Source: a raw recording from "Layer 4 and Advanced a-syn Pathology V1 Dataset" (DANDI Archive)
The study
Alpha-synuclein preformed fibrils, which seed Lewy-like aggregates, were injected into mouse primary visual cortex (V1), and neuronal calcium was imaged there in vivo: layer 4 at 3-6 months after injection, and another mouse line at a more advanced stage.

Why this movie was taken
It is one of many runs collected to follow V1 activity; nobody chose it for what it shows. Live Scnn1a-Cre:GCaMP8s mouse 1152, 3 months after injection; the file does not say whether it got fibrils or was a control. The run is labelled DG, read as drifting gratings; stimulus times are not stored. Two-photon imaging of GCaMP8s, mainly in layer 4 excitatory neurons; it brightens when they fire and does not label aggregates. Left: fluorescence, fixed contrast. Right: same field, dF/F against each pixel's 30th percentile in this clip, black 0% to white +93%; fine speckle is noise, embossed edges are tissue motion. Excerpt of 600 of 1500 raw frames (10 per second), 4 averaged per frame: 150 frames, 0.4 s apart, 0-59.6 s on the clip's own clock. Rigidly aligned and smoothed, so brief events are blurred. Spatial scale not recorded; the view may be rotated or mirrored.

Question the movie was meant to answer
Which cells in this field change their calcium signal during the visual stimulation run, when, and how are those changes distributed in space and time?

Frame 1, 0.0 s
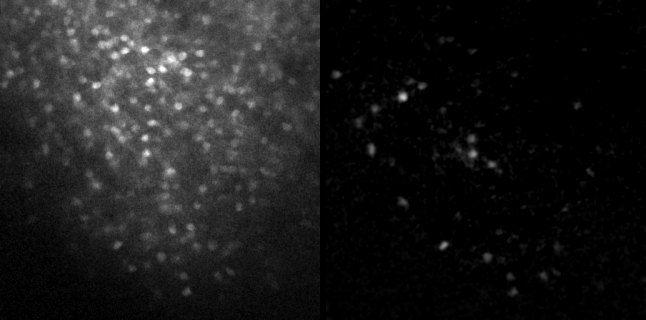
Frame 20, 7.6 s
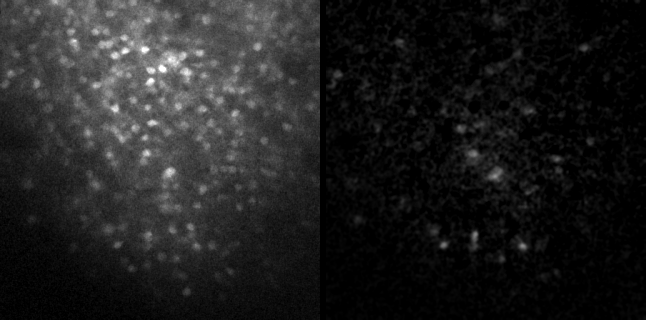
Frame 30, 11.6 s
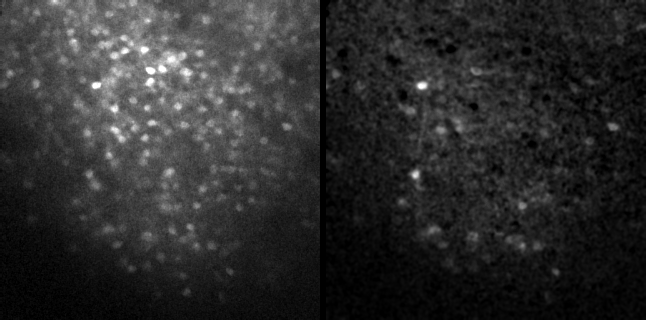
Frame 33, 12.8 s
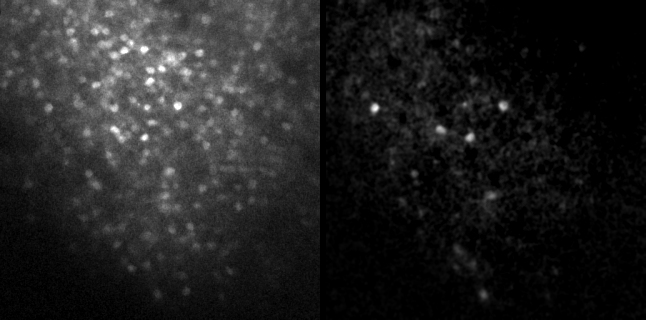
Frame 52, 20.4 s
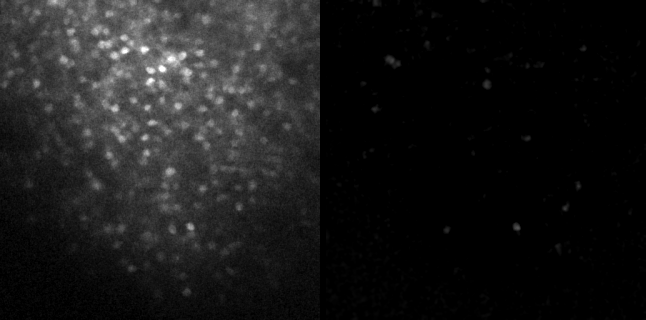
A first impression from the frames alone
The dark holes are not fixed non-responders: two somata swap between active and dark in opposite epochs. By position, one upper-group soma is active at 3.2, 22.8-23.6 and 35.6-40.8 s but is a dark hole at 27.2 and 51.2 s. Another, toward the opposite flank, is dark at 11.6, 38.0-38.8 and 59.6 s but active at 13.6 and 27.2-28.8 s. The flank cell that led at 11.6 s and returned at 44.0 s also appears as a hole at 51.2 s. Opposite tuning would produce such alternation, with failure to follow the neuropil at non-preferred gratings or true suppression. A depth that alternates between two planes could mimic it, especially at 27.2 s when raw signal truly fell.

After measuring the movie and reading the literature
Same cells look dark, then bright
In this mouse visual cortex movie three cells that look like dark holes at some moments glow at others, so a hole is not a fixed silent cell, but what makes a cell lag behind the brightening around it could not be tested without stimulus times.

Untested first. Stimulus times, full-rate unclipped data and a depth stack are not available, so neither opposite tuning nor suppression nor local depth change can be settled, and these cells could not be found in another run.

What is seen stands. Three of three named somata are dark holes at some times and glow at others. Of 200 non-soma positions, at most 2.5% are as dark at the same moment as each named hole. One claimed hole, A at 51.2 s, is weak. Glowing, dark and resting patches share a centre within about 2 px. Across the field 52 of 65 hole somata are active at other times, as are 59 of 95 others, and 11 of the 65 never are. So most holes, not all, are cells with activity of their own.

I first thought a hole was only a bright resting cell whose small change is divided by a large baseline. My own test failed that. All 35 never-active unsaturated somata brighten with their surround (14.0 vs 14.9%), and the field rise is proportional to brightness, without an additive light leak. A hole is therefore a moment when that particular cell does not share the rise. Either it is not driven then, or its own ongoing signal is lower. A 4 s field rhythm and stepwise switches of the active group suggest gratings, and holes exceed background clearly in all four grating runs and only slightly in the two spontaneous runs, but that comparison was made after the fact and in different fields.

The opposition of A and B is weaker than the title implies. Their r of -0.64 is the extreme of thousands of pairs and is matched in 43% of shuffles; both are active together at 42 s. Reciprocal hole/active pairs exceed shuffles in four of six movies, including one spontaneous run, and not in one grating run.

One episode is notable: A's raw signal falls to about 500 at 28.8-30.8 s, the only such fall of 160 somata not shared by its surround. Ending of ongoing firing is enough to explain it; similar falls occur in spontaneous runs.

Processing matters. The right panel hides values below baseline, its 30th percentile comes from this one minute, and averaging four frames blurs events. These can exaggerate a hole, but they did not create the raw changes in B and F. Field focus looked stable at 26-33 s, although the lowest structural match was frame 70.

The nearest work read, PMC5519560, shows reliable field-wide neuropil responses that single V1 somata need not share. Nothing here bears on alpha-synuclein.

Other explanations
Division by a bright soma's own baseline as the main cause: about 10%. For: modest rho with F0 ratio. Against: never-active somata follow the ring fully.
True suppression below resting rate: about 12% in general. For: if the proportional field rise is an optical or whole-field gain, a hole is a real relative fall of the soma; B while quiet is 21 raw units lower when A is active, A 77 lower when B is active (confounded by sub-threshold activity and clipping). Against: only 7% of unsaturated hole cell-frames are more than 5% below soma baseline; B's lowest values occur with A anywhere from 4 to 54%.
Focal-plane alternation: about 5%. At 26-33 s structure correlation is 0.969 vs mean 0.975, though the single lowest frame, 0.957, is frame 70, next to A's hole; quiet-soma contrast 1.01 and median change +1.4%, neighbours of A move from -24 to +15%. No depth stack, so local tilt is not excluded.
Overlapping different somata: about 3%; centroids agree within about 2 px, but a cell directly above or below is not excluded.
Clipping of the left panel: rejected as cause; B and F are unclipped in their holes and A reaches 74% on the right panel.

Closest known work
Nearest: PMC5519560 (opened, passages): mouse V1 L2/3 with gratings; neuropil is strongly driven, more reliable than neighbouring somata and coherent across the field, with soma contamination near 0.6. Same: a reliable field-wide rise that individual somata need not share. Differs: L2/3, stimulus known; no dark holes or swapping cells in passages read. Left as new: only this description of holes on a dF/F map.
PMC7092962 (opened, passages): about 90% of L4 cells respond to gratings and are orientation selective. Same: different L4 cells in different epochs. Differs: stimulus known.
PMC5955878 (opened, passages): V1 cells whose participation changes between absence seizures. Differs: seizures.
PMC8643497 (opened, passages): alpha-synuclein seeding with cortical calcium imaging; striatal seeding, no alternation in passages read.
PMC8815790 (opened, passages): background unmixing method only.

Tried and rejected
Simple baseline-division account of holes: rejected as general by checks.
Hole state as a marker of a special class: hole somata are active somewhat more often than others (52/65 vs 59/95), and number of hole frames hardly follows number of active frames (rho 0.09) or excess floor (rho 0.10).
Excess of strongly negative pairs (r below -0.35): 4.8% vs null 3.55%, maximum 4.24% in main; also in spontaneous rec_16238917 (15.5 vs 11.0%), not in rec_16239102.
Matching the field in other runs of the mouse: failed.
Repeats of a stimulus pattern by 4-s folding: neighbouring windows alike, no clear recurrence.

